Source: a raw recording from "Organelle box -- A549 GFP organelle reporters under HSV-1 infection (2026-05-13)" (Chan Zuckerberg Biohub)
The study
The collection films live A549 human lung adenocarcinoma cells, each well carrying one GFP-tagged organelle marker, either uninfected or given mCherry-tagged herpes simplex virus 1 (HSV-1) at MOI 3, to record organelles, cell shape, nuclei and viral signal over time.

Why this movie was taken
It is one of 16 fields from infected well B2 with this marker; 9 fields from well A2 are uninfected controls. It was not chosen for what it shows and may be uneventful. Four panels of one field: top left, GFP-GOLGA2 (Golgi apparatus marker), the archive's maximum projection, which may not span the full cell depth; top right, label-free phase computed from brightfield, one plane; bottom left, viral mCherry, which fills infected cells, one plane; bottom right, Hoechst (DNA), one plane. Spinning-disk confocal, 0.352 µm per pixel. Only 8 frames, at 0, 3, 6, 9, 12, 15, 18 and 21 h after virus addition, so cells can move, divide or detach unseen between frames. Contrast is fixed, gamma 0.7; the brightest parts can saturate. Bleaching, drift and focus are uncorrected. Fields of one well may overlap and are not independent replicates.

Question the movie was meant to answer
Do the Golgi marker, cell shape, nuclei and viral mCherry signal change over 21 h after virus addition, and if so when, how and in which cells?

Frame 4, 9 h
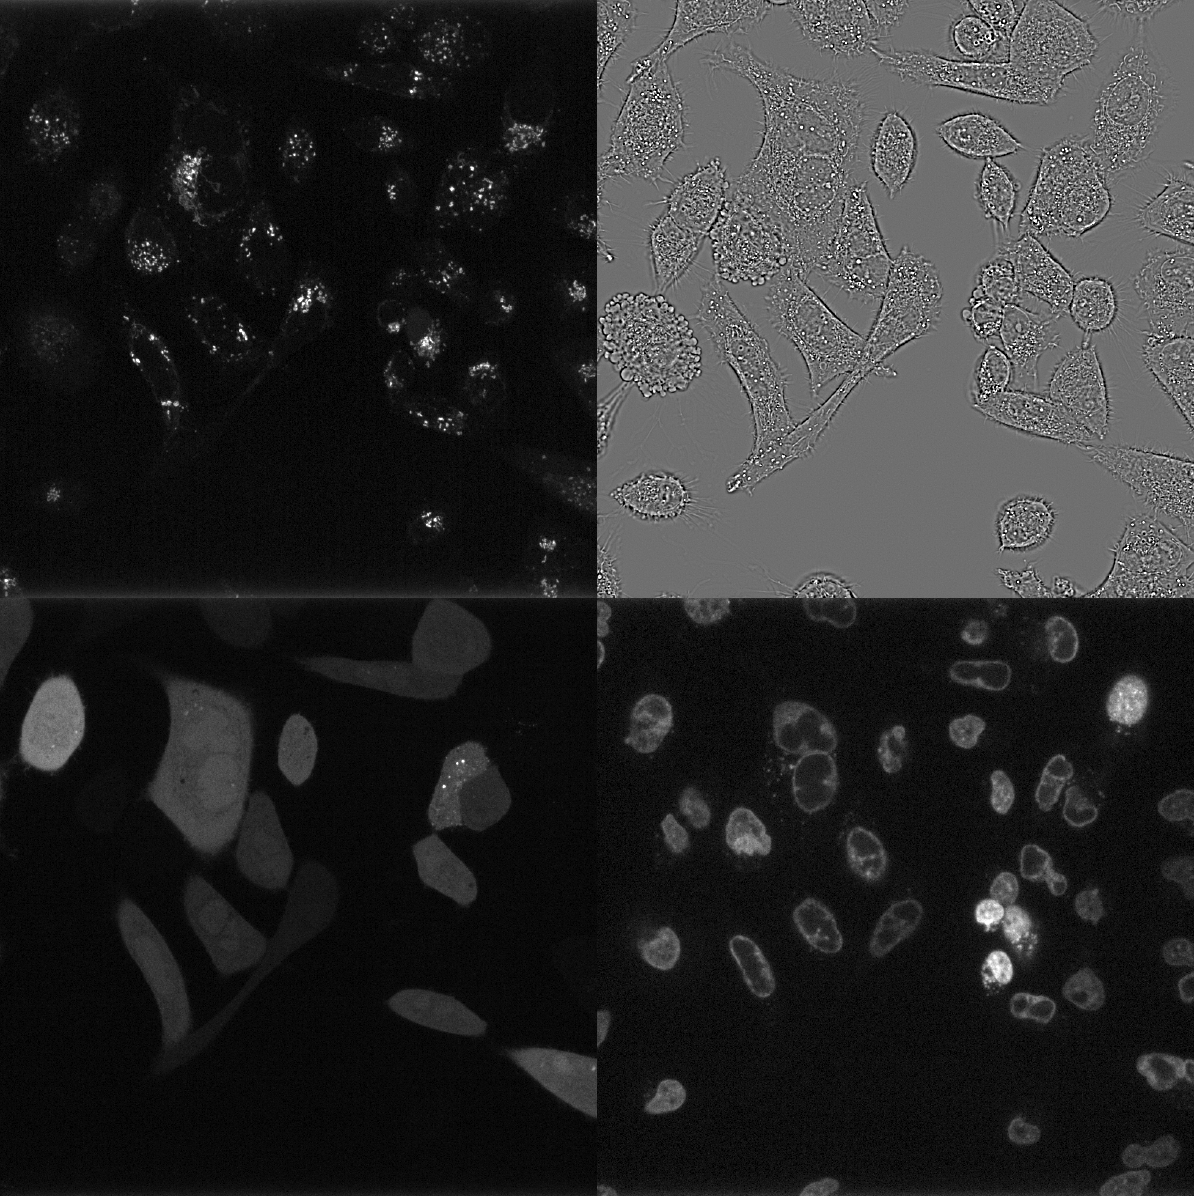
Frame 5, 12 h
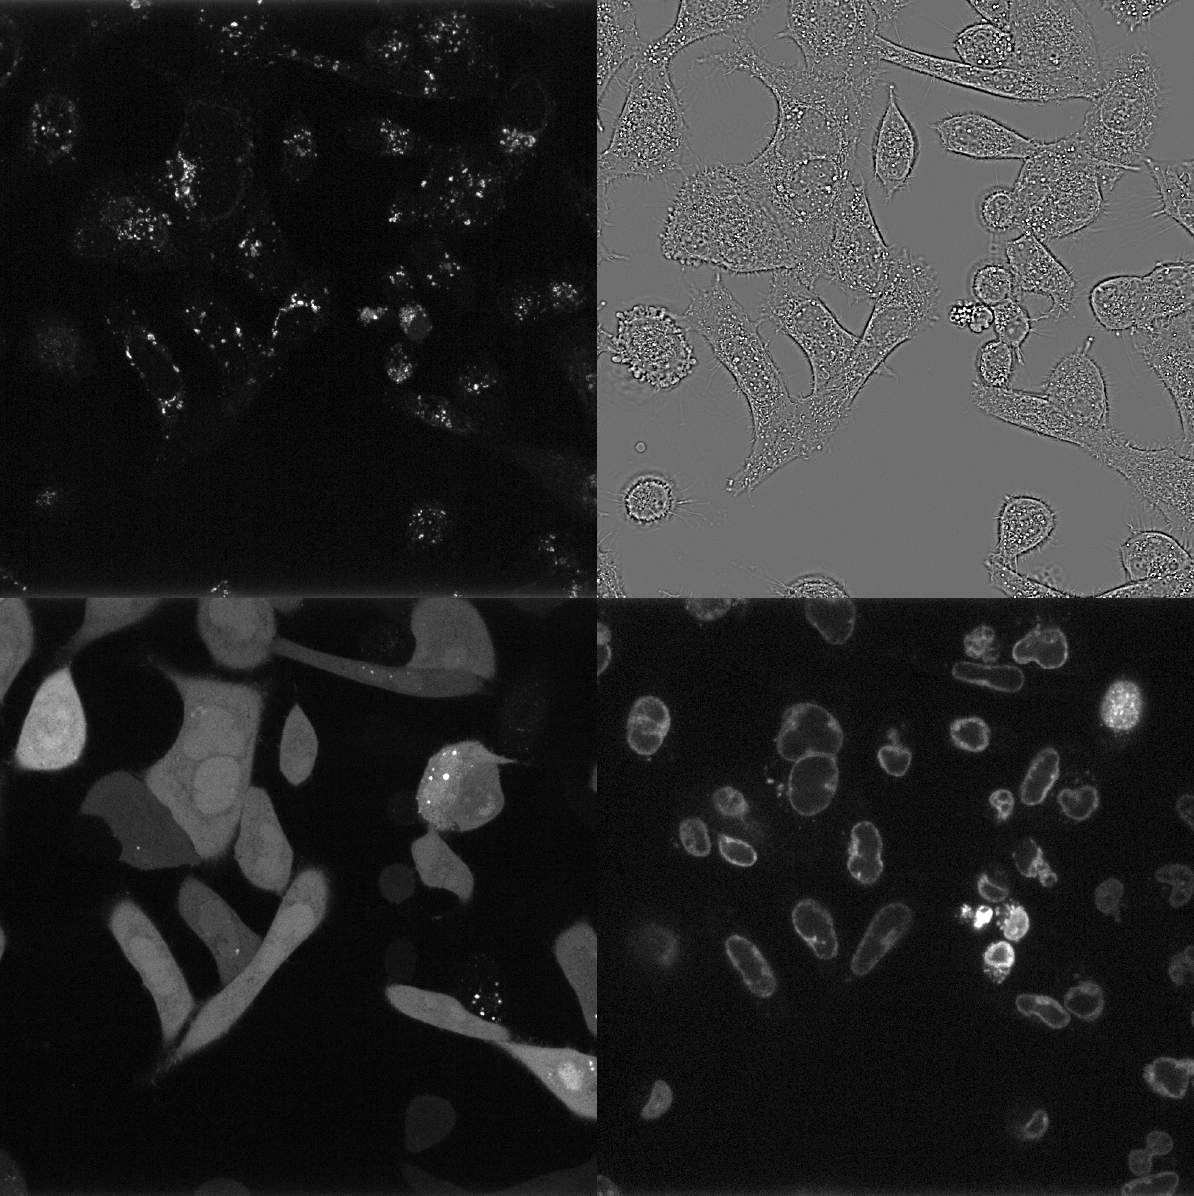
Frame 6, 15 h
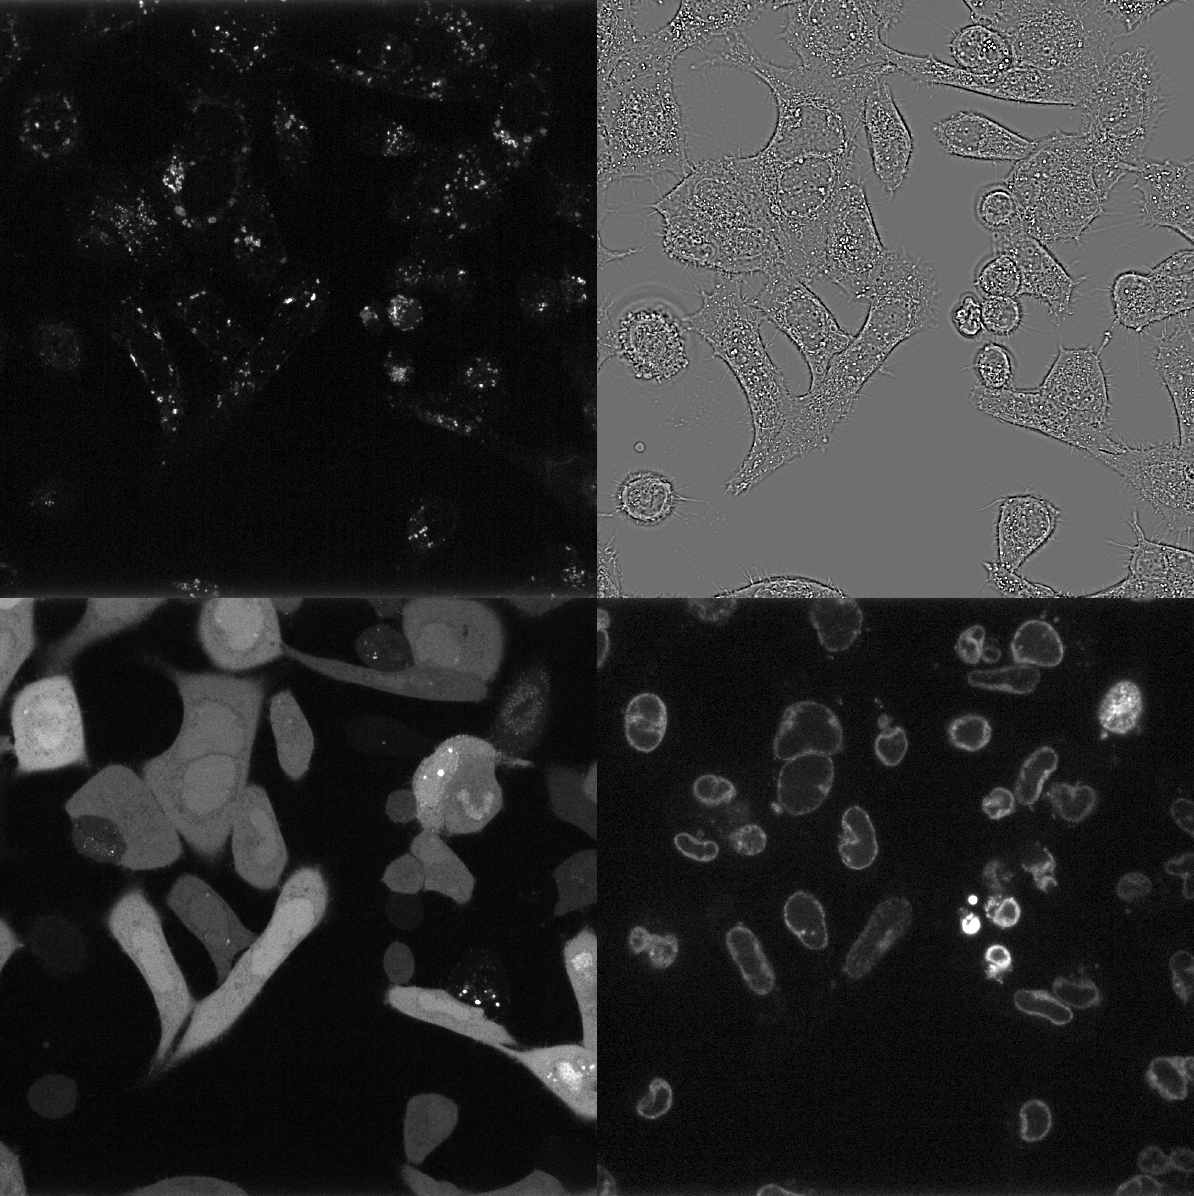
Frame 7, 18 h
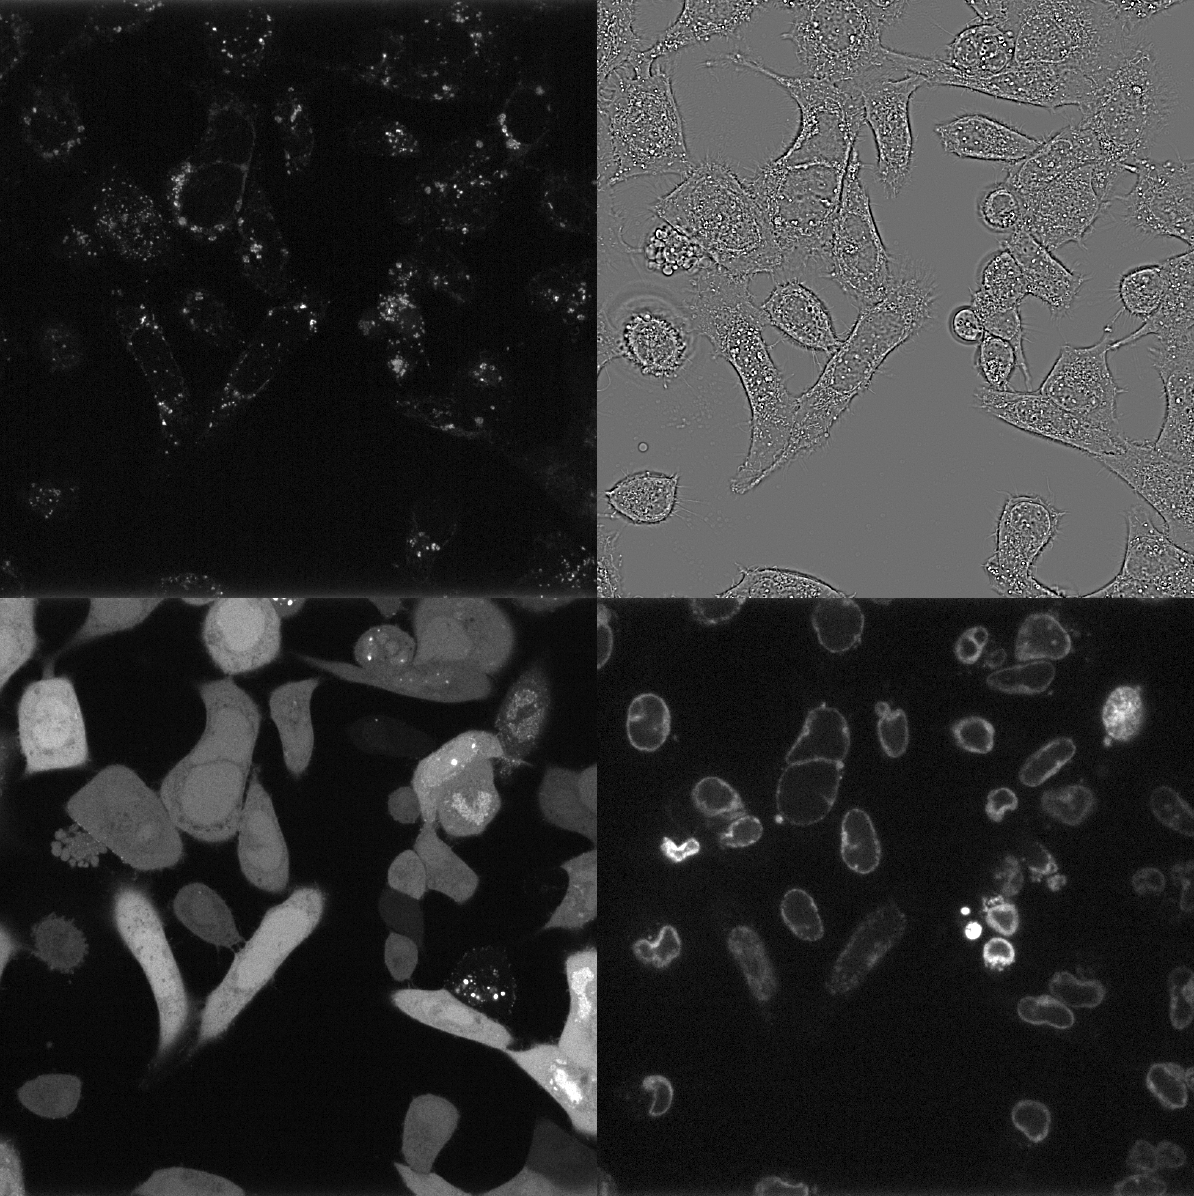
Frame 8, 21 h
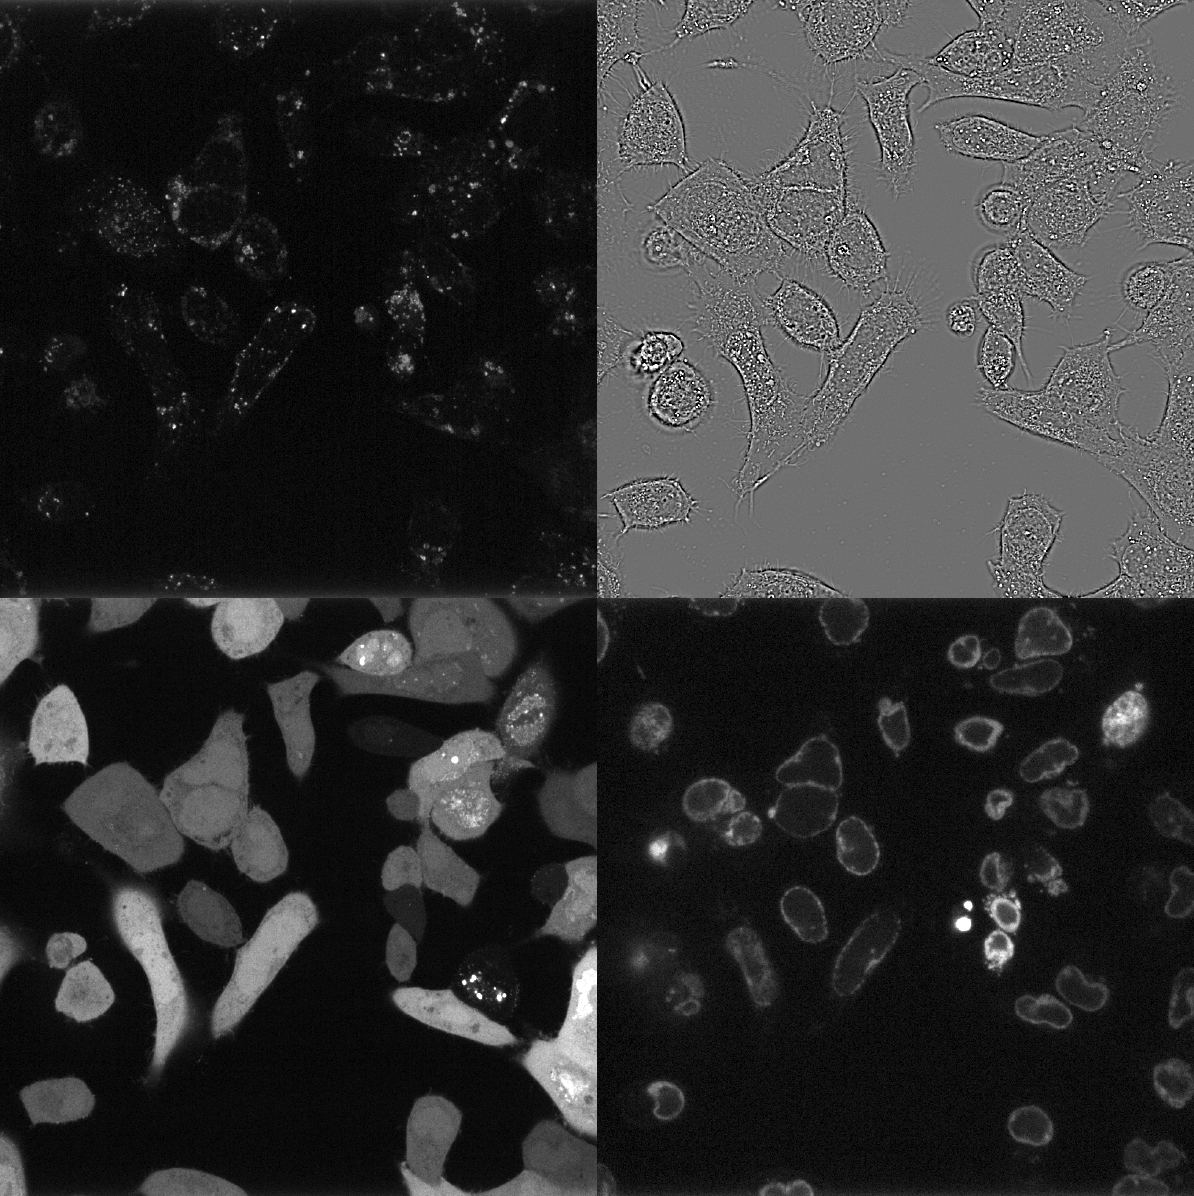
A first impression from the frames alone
Two mCherry patterns, diffuse and punctate/granular, with the second concentrated on one side. Left-hand cells mostly show smooth mCherry throughout the cell. On the right, several cells show puncta, granules or bright nuclear patches: the contacting pair, the puncta-only cell, the speckled nucleus, the late upper-right rounded cell and the bright cells at the lower-right edge. The patterns coexist at the same hours and at both high and low overall expression, so stage alone is not an obvious explanation. Inference: a locally spreading viral variant, mixed fluorescent products in the stock, or a local difference in focal plane or infection timing could produce the clustering.

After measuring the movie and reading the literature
Herpes-infected cells glow smoothly or in specks
Among cells infected side by side with the same red-tagged herpes virus, some fill evenly with red while others (53 of 143 nuclei at 21 h in four fields) show bright specks or grains in the nucleus, and 92 of 104 tracked nuclei kept their type; granular cells favour the right in this movie, but this is not shown to be general in the well.

The first reader saw smooth and granular mCherry cells, the granular ones mostly on the right. The cause cannot be tested here: neither the tagged gene nor the virus genotype is known, and mCherry is one slice, so puncta in other planes may be missed.

The two patterns are real. Granular nuclei numbered 53 of 143 at 21 h and occurred in 4 of 4 infected fields, all of one well; 2 of 2 controls had none. Spots are denser in nuclei than in cytoplasm in all four fields, although only 206 of 383 lay inside nuclei at 15 h. In overlays the large puncta sit inside the chromatin rim while Golgi spots lie mostly elsewhere. Texture is a continuum, so 'two types' is partly a cutoff.

In the main movie granular cells favour the right: 14/22 against 3/18 at 15 h and 9/21 against 2/18 at 21 h. The excess stays in brighter nuclei, where dim noise matters less (10/17 against 2/16; 7/19 against 1/17). A separate spot count shows the same direction without significance (p=0.17-0.28). The side was picked after looking. The other three fields do not show a common side: two lean right and one left at 21 h, jointly p=0.45. Granular cells neighbour each other above chance at 12-18 h, not at 21 h; touching and multinucleate cells weaken that test.

Focus does not explain it. Panel sharpness favours the granular side in two fields, but nuclear rim sharpness does not correlate with texture in any frame tested. Stage alone also fits poorly: 92 of 104 tracked nuclei kept their class, and only 3 of 67 initially smooth ones became granular. The right cell of the contacting pair is one clear change. Right-hand cells are dimmer, so a local difference in timing is still possible.

The reading I favour, inferred and only at even odds, is one partly soluble red product that gathers in nuclear viral structures to a degree set by each cell. A stock with two red products is the main rival; persistence and the puncta-only cell suit it. A locally spreading variant has little support.

Nagel and colleagues already described grainy and aggregate nuclei among HSV-1 cells with tagged VP26 (PMC3432071), and a review describes aggregates and mixed plaques in such viruses (PMC4664988). This is a new case of a known kind. What is left as new is the count and persistence of smooth and granular cells here, and a warning that mCherry is not an even cell fill in this dataset.

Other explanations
1. Mixed stock (soluble mCherry genomes plus fusion-like genomes, both seen in coinfected cells), or a partly cleaved fusion: about 35%. For: class kept in 92 of 104 tracks, puncta-only and persistently smooth cells. Against: textures are continuous, 12 tracks change class, and nothing shows genotype or tag.
2. Local spread of a variant making the clustering: about 5%. For: granular cells neighbour each other more than shuffled labels at 12, 15 and 18 h (p=0.008, 0.003, 0.040), unevenness |R-L| over all four fields p=0.001-0.027. Against: neighbour test p=0.089 at 21 h; |R-L| without the main field p=0.052, 0.022, 0.235, 0.117; puncta are already in every field by 9 h; touching, split or multinucleate nuclei break independence.
3. Focus tilt: about 5%. For: whole-panel Hoechst sharpness is higher on the right in the main movie, and left in B0, matching their granular sides. Against: B14 and B15 do not match; per-nucleus rim sharpness is not higher on the right in the main movie at 12-18 h (0.222-0.247 right, 0.260-0.274 left) and does not correlate with texture (rho -0.08 to 0.05, p>=0.32).
4. Infection stage or brightness alone: about 5%. For: in the main movie the granular, right-hand cells are dimmer (15 h medians 116 right, 240 left), so later infection there is possible. Against: bias stays in brighter nuclei; first-positive times overlap; only 3 of 67 initially smooth tracks end granular.

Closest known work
Nearest: PMC3432071 (passages opened), HSV-1 with fluorescent VP26; single cells were classed as none, single capsids, grainy nucleus or nuclear aggregates, with aggregation dependent on tag, cell type and infection progress. Same: grainy and aggregate nuclei mixed among infected cells. Differs: known capsid fusion, Vero and other cells, no evenly filled whole cells or spatial test in the passages read. Left as new: counts of smooth and granular cells and their persistence in A549 with this unnamed mCherry virus.
PMC4664988 (passages opened): review; FP-VP26 including mCherry in PRV makes capsid puncta and aggregates; mixed plaque sizes and suspected compensatory mutations. Precedent for mixed stocks, but not for smooth versus granular cells.
PMC7948757 (passages opened): eYFP-ICP0/gC-mCherry HSV-1; localization marks four stages and cells differ at one time. gC-mCherry is juxtanuclear and membrane, not nuclear.
PMC3116869 (abstract only): PRV with nuclear VP26-mRFP and a second virus whose reporter fills cells; a deliberate version of mixed products.
PMC6570482, PMC5671993, PMC10374626 (abstracts only): single-cell differences in HSV-1 infection.

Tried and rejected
Area-based spot measure counted cell edges and noise; not used. Spot count over dilated nuclei picked up neighbours' edges; it gave no significant side bias at >=3 spots and is reported as contrary. It also gave 34 of 95 tracks spotted in >=2 frames and 55 never. Eroded-nucleus texture, checked on tiles, was used instead. Padded cross-correlation for overlap gave a score above 1 and was discarded; a proper one gave 0.41-0.60, undecided. Brightness correlated inconsistently with spots (rho -0.47 to 0.39). My earlier statement that focus was unmatched in B0 was wrong: B0 is sharper on its more granular left side by the whole-panel measure, so a per-nucleus focus test was run. The mCherry and Hoechst panels are single slices, not projections, so smooth cells may hold unseen puncta in other planes; maximum projection (GFP only) cannot have produced the pattern. Display gamma and clipping change contrast and size of the brightest puncta (saturation up to 0.9% of the panel), but values were linearised and smooth and granular cells share each frame. Tracking over 3 h gaps may swap cells.

